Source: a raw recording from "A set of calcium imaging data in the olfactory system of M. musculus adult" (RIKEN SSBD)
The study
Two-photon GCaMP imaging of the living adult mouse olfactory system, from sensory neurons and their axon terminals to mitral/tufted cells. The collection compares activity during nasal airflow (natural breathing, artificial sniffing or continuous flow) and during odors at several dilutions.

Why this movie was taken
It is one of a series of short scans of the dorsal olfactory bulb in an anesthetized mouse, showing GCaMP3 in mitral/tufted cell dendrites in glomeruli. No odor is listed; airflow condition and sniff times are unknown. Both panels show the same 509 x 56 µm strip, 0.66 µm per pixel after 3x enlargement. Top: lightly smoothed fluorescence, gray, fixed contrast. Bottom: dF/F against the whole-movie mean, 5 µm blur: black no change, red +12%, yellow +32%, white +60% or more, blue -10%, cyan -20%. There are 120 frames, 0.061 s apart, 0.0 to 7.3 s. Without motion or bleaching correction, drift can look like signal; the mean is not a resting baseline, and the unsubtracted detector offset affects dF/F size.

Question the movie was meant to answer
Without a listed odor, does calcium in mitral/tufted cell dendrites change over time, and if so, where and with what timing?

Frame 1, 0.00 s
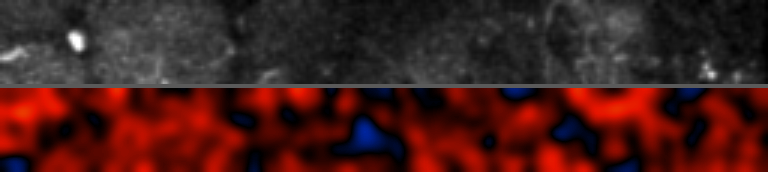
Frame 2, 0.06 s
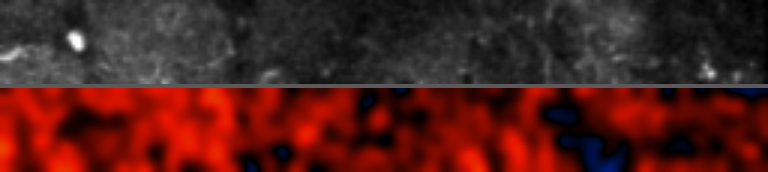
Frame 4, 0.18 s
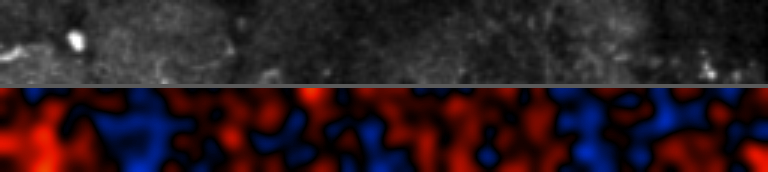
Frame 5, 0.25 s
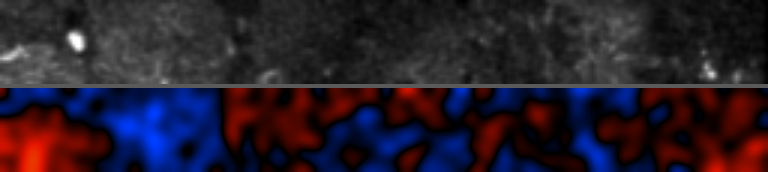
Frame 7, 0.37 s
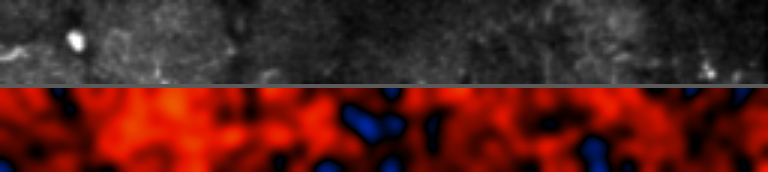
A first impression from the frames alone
One glomerulus-sized patch carries a highly regular rhythm of about 2.9 Hz without a listed odor. Seen: the large patch alternates above and below its mean throughout the kymograph. Peaks noted between 0.37 and 7.30 s lie about 0.30-0.37 s apart, and the swing often stops at the patch border (0.25, 3.50 and 5.21 s). Known: airflow can drive sensory neurons without odor, and anesthetized rodents breathe at 2-4 Hz. Inference: inhalation-paced input that is strong in this receptor's glomerulus is the best reading. The same pacing would also come from breathing-linked tissue motion.

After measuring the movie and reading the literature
Breathing-like calcium rhythm in olfactory bulb glomeruli
With no odor listed, one patch of the mouse smell-processing brain area brightens and dims about 2.9 times a second, probably with each breath or sniff, and nearby patches share the beat at different strengths.

Not tested, and not testable here: whether airflow paces this signal. There is no breathing trace, nostril block or red reference.

A glomerulus is a ball of neuropil where sensory axons of one receptor type meet mitral/tufted dendrites. Breathing drives bulb activity without odor (established). The first reader saw a 2.9 Hz beat in one patch and read it as inhalation-paced input.

The beat is seen. The large patch has a narrow line at 2.89 Hz, the same in both halves, with 21 peaks 0.344 s apart and 8.3% amplitude, about 18 times the median at other frequencies. Both panels show it. At 0.25, 3.50 and 5.21 s the neighbor goes the other way.

It is not one patch. In 30 of 32 blocks the beat exceeds every other frequency tested, and at the 21 large-patch peaks the neighbor is also above zero in 19. Glomerulus-sized patches share one pace and differ in strength. The middle patch peaks about 23 ms later (95% interval 14-36 degrees, where 1 degree is about 1 ms); the neighbor and far lags cannot be told from zero.

Tissue movement was the main rival. A sideways shift of about 0.05 um exists, and regressing whole-field sharpness cuts the large patch from 8.3 to 4.0% or less. That measure contains the brightness itself, so focus was tested in weakly beating regions: their fine contrast varies by 0.0 and 0.9%, while simulated defocus gives 5.7 and 7.1%. Removing shifts and this contrast leaves 7.05%. Movie 29 shows slightly more focus change (0.8 and 1.5%), so a minor contribution remains.

The beat repeats in 2 of 2 other strips, each with strong and nearly silent regions. Strips 17 and 18 are adjacent in movie 12, and their amplitude profiles match across the seam better than in 27 of 27 shifts. This ties the pattern to tissue, but those two are one animal.

Best explanation: dendritic calcium paced by breathing or sniffing, about 85%. Pacing is inferred; trace odor, local bursting and an aliased heartbeat are not excluded. Receptor specificity is untested.

The record says strips were scanned to follow sniff cycles. The probable source, Iwata et al. 2017, could not be read. The nearest opened paper, PMC7378796, already reports sniff-locked baseline calcium in most sensory-axon glomeruli and many tufted cells of anesthetized mice. Nothing new in kind remains, so it scores low.

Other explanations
1. Breathing-linked motion or focus change as main cause: about 4%. For: small 2.9 Hz shift, whole-field sharpness changes, loss of signal under whole-field sharpness regression. Against: weak-region focus test with positive control, tracker control 0.30-0.34 px for 0.3 injected, borders, lags. The simulated focus change is a blur of one plane and does not model tissue entering from other depths.
2. Illumination or detector ripple: under 1%; would scale all tissue alike.
3. Aliased faster beat, such as the heart (about 13.4 Hz needed, Nyquist 8.2 Hz): about 2%; not excluded.
4. Tufted-cell bursting not paced by air: about 5%. Known to burst at theta rates and be entrained by input (cited in PMC13116878). One shared frequency and near-synchrony favor a shared drive, but nothing here tests it directly.
5. Trace odor carried by each breath: same pacing; cannot be separated from pure airflow.
The small remainder covers unlisted causes.

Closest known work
Nearest opened: PMC7378796. Same: ongoing sniff-locked calcium in anesthetized mice, in 90-100% of 215 sensory-axon glomeruli, 67.5% of tufted and 17.8% of mitral cells, with varied timing; mean sniff interval 412 ms. Differs: sniffs measured, GCaMP6f, cell bodies and axons rather than mitral/tufted dendrites in glomeruli.
PMC13116878 (opened): glomerulus-specific basal activity reduced by plugging a nostril; slow ratiometric levels, mainly awake.
PMC3610170 (passages): breath-linked fluorescence in mitral/tufted cells, wide-field GCaMP2; breathing 0.79 Hz under anesthesia, slower than 2.9 Hz, so a mild point against natural breathing at this rate in every anesthetized preparation.
PMC6597857 (passages): clean-air responses in only 9.5% of superficial tufted and 0 of 89 mitral cells at slow artificial inhalation; this speaks against widespread airflow drive in that setting.
PMC8007577 (passages): respiratory drive attributed mainly to receptor-cell pressure sensing.
Iwata et al. 2017: not opened.
Left as new: nothing in kind; only the numbers for these strips.

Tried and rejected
Could the display have made it? No projection or excerpting: all frames were used. Blur (5 um) and the whole-movie mean cannot create a frequency, but the mean makes 'below zero' relative, and blur softens borders. The rhythm is in both panels. Offset and display contrast affect percentages, so the ranking of dim patches (neighbor, middle) is unsafe. The bright body is clipped in 2.2% of values, so its 0.6% may be somewhat low.
Raster delay as cause of the lag: patches were averaged over identical rows. The large patch has a top-to-bottom phase gradient of about 36 degrees as row scanning would give, but the far patch, and the middle (17) and right (29) patches, do not show it clearly, so the scan timing is not established.
Whole-field sharpness regression: removes much of the signal; judged confounded, replaced by weak-region contrast with a control.
Sharpness in a check is not brightness-normalized, so its 1.6% is not a focus measure.
Registration script failed once and was replaced. Large patch seeming cold in movie 17: that strip lies above the glomerulus, whose top edge is hot at the seam.

